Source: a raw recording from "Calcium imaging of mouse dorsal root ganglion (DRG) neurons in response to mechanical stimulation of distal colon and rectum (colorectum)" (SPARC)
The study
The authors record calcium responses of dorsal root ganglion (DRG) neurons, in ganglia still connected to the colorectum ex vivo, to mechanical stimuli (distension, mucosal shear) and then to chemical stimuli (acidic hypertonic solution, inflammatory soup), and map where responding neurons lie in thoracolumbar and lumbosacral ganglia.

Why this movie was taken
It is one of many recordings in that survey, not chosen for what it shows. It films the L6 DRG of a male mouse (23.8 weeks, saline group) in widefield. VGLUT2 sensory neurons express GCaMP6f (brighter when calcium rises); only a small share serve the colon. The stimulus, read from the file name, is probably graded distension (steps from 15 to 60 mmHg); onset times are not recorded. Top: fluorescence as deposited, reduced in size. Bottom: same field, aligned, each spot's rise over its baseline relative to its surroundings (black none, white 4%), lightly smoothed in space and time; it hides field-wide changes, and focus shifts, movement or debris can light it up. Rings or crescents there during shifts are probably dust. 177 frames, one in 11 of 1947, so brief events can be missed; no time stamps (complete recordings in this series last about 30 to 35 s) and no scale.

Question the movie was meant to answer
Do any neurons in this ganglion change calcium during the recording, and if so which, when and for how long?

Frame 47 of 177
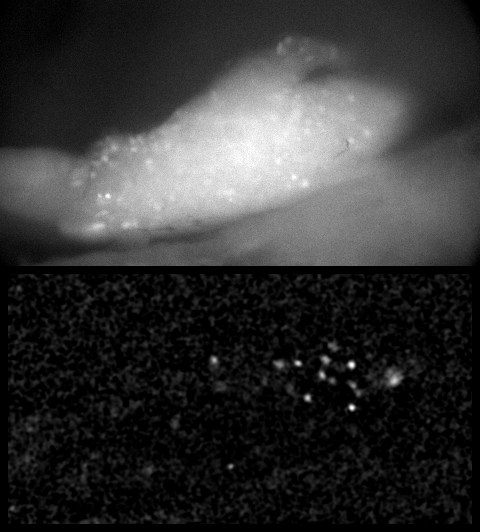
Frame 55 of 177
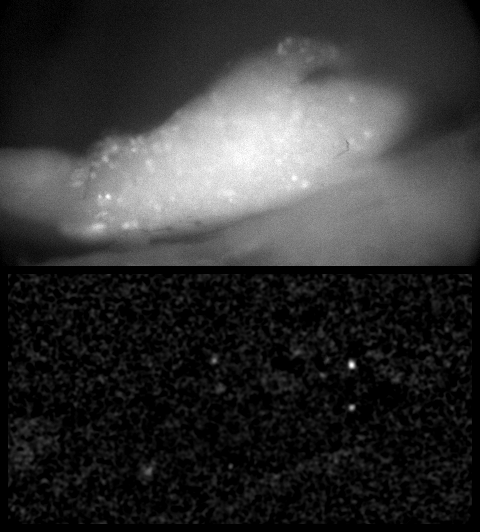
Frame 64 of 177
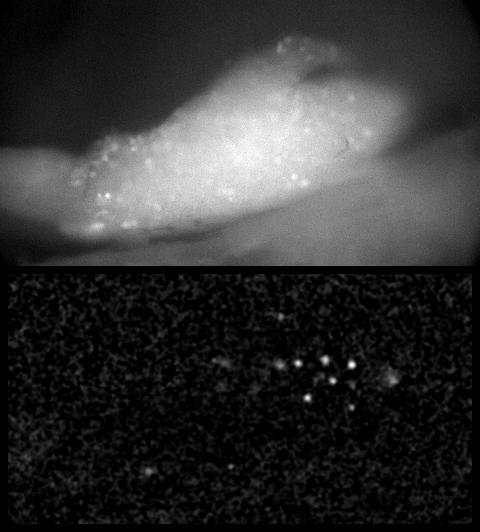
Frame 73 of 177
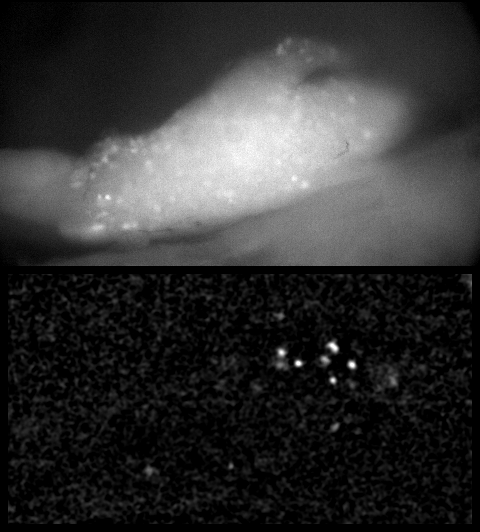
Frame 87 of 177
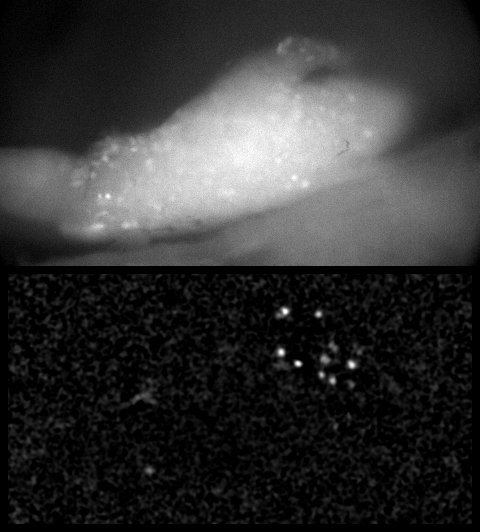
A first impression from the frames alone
One neuron comes on only late in each of three steps and outlasts the third release. Frames show this spot near background early in steps 1, 2 and 3. It appears only near the end of each (about frames 46 to 51, 86 to 87 and 116 to 121). After step 3 it stays visible through the pause to about frame 133, and by frame 136 of step 4 it is gone. Its neighbour rises at or near the onset of those steps. A delay of several seconds repeated in three steps is unlikely to be spontaneous. Inference: a slowly driven afferent responding to accumulated stretch, a wall contraction evoked by distension, slow calcium summation, or delayed drive from neighbours. The loss in step 4 after its after-discharge suggests depression or refractoriness.

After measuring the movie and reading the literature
Late-firing gut neuron is probably just bursting intermittently
One sensory neuron in one mouse was brightest near the end of three of four presumed gut stretches, but it also flickered at stretch onset, showed no such response in three other presumed stretch recordings, and in two gut-flow recordings was active beforehand and fell quiet while neighbours fired.

The late timing does not stand as a reproducible property of this neuron. It occurs in three of four steps of this movie and in none of three other distension movies. Once choice among 69 active spots is allowed for, chance timing does as well with P=0.22. The tests that would identify a mechanism, such as pressure, wall movement or drugs, cannot be run here.

The neuron itself is real. It is a compact soma beside an onset-responding neighbour. Its late peaks of 6-7% appear in unfiltered fluorescence and after overlapping cells are separated. Movement is at most 0.2 px, and three neighbours explain 14% of its variance. Frame thinning blurs exact timing but could not create rises lasting many frames.

The description is only partly right. Bumps at frames 32, 63, 97 and 106 precede the late climbs, which start 18, 19 and 9 frames after population onset. The discharge said to outlast the third release is a decaying late burst plus a new bump at frame 132, at the fourth onset. The cell was therefore not refractory at that moment, though it was quiet for most of step 4. In favour of the first reader, this cell ranks first of the 69 spots for late bias, and it was quiet before the first step.

Two shear movies change the picture. In both, the cell is already active when filming starts, goes quiet for 18-21 frames just as neighbours respond, and recovers around stimulus end. Its quiet level, 1.8%, is close to its floor in distension movies. Among 25 and 18 active spots it is the most suppressed in both movies, and no other spot is suppressed in both. A shorter unexplained pause in one movie counts against strict stimulus control.

I favour a neuron with its own intermittent bursting, modulated by gut events (60%), over a slow stretch- or contraction-driven afferent (20%) or suppression with late rebound (15%). Firing is inferred from calcium, and stimulus times from neighbours.

The nearest known result I opened is ongoing discharge of colon afferent endings under maintained stretch with muscle paralysed. The two optical studies from the source group sort neurons by excitation and, in the text read, mention neither late onset nor pauses. What may be new is the pause during flow. It rests on one cell, one mouse and two of two shear movies opened, with a third left unopened. Flow could act through pressure loss or cooling, so I give that reading 0.5.

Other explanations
1. Slowly recruited tension- or contraction-driven afferent (about 20%). For: late peaks in 3 of 4 steps; cell 285,45 also peaks late in steps 2 and 3 (86, 121), r=0.82 with the target in step 3. Against: onset bumps; variable lag (18, 19, 9 frames); no late rise in step 4; 0 of 3 other runs; r with 285,45 only 0.12 in step 1 and 0.41 in step 2. The deciding tests (pressure, wall image, nifedipine) cannot be run.

2. Stimulus-suppressed neuron with rebound or escape late in a step (about 15%). For: quiet during 2 of 2 shear stimuli; quiet at 67-79 in step 2 and from 140 in step 4. Against: no activity before step 1 to suppress; strongest activity is inside steps.

3. Slow calcium summation alone (below 5%). Against: signal returns near baseline inside steps; published somatic transients last 1.31 s.

4. Contrast filter, neighbour bleed, drift or focus (below 3%). Against: unfiltered and jointly fitted traces agree; movement at most 0.2 px.

5. Depression explaining the quiet step 4: not testable; the bump at 132 shows the cell was not refractory at that onset.

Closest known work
Nearest opened: PMC3791392. Same: ongoing discharge of mouse colorectal spinal afferents under maintained stretch, with nifedipine and hexamethonium, so contraction is not needed. Differs: nerve endings, not somata; no late onset in brief steps and no pause during flow in the passages read. PMC7991386 (opened) and PMC6513768 (opened): same preparation and stimuli, four excitation-based classes; no latency or paused cells in what was read. PMC6288476 (opened): review; pelvic muscular afferents adapt slowly to maintained distension, the opposite shape to a late rise. Sengupta and Gebhart 1994 is only in its reference list and was not read. Left as new: possibly the pause during flow, in one cell.

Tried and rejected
Filter masking: rejected, unfiltered fluorescence has the same shape. Neighbour bleed: rejected. Drift and field-brightness jumps near 87, 96, 122 and 131: movement at most 0.2 px, and the jumps do not match the cell's trace. Averaging and frame thinning: one frame in 11 and smoothing over about 1 frame blur fine timing and can hide brief spikes, but the late rises last many frames and cannot be made that way; the pause lasts 18-21 frames. Fixed latency: rejected. Late timing beyond chance: not established (P=0.22 after selection). Shared late drive with 285,45: inconsistent. Wrong focus in other distension runs: less likely, as fields register (local correlation 0.93-0.98) and the adjacent soma responds, but not excluded for Lyr0_2. A check failed on a formatting error and was rerun as a check.

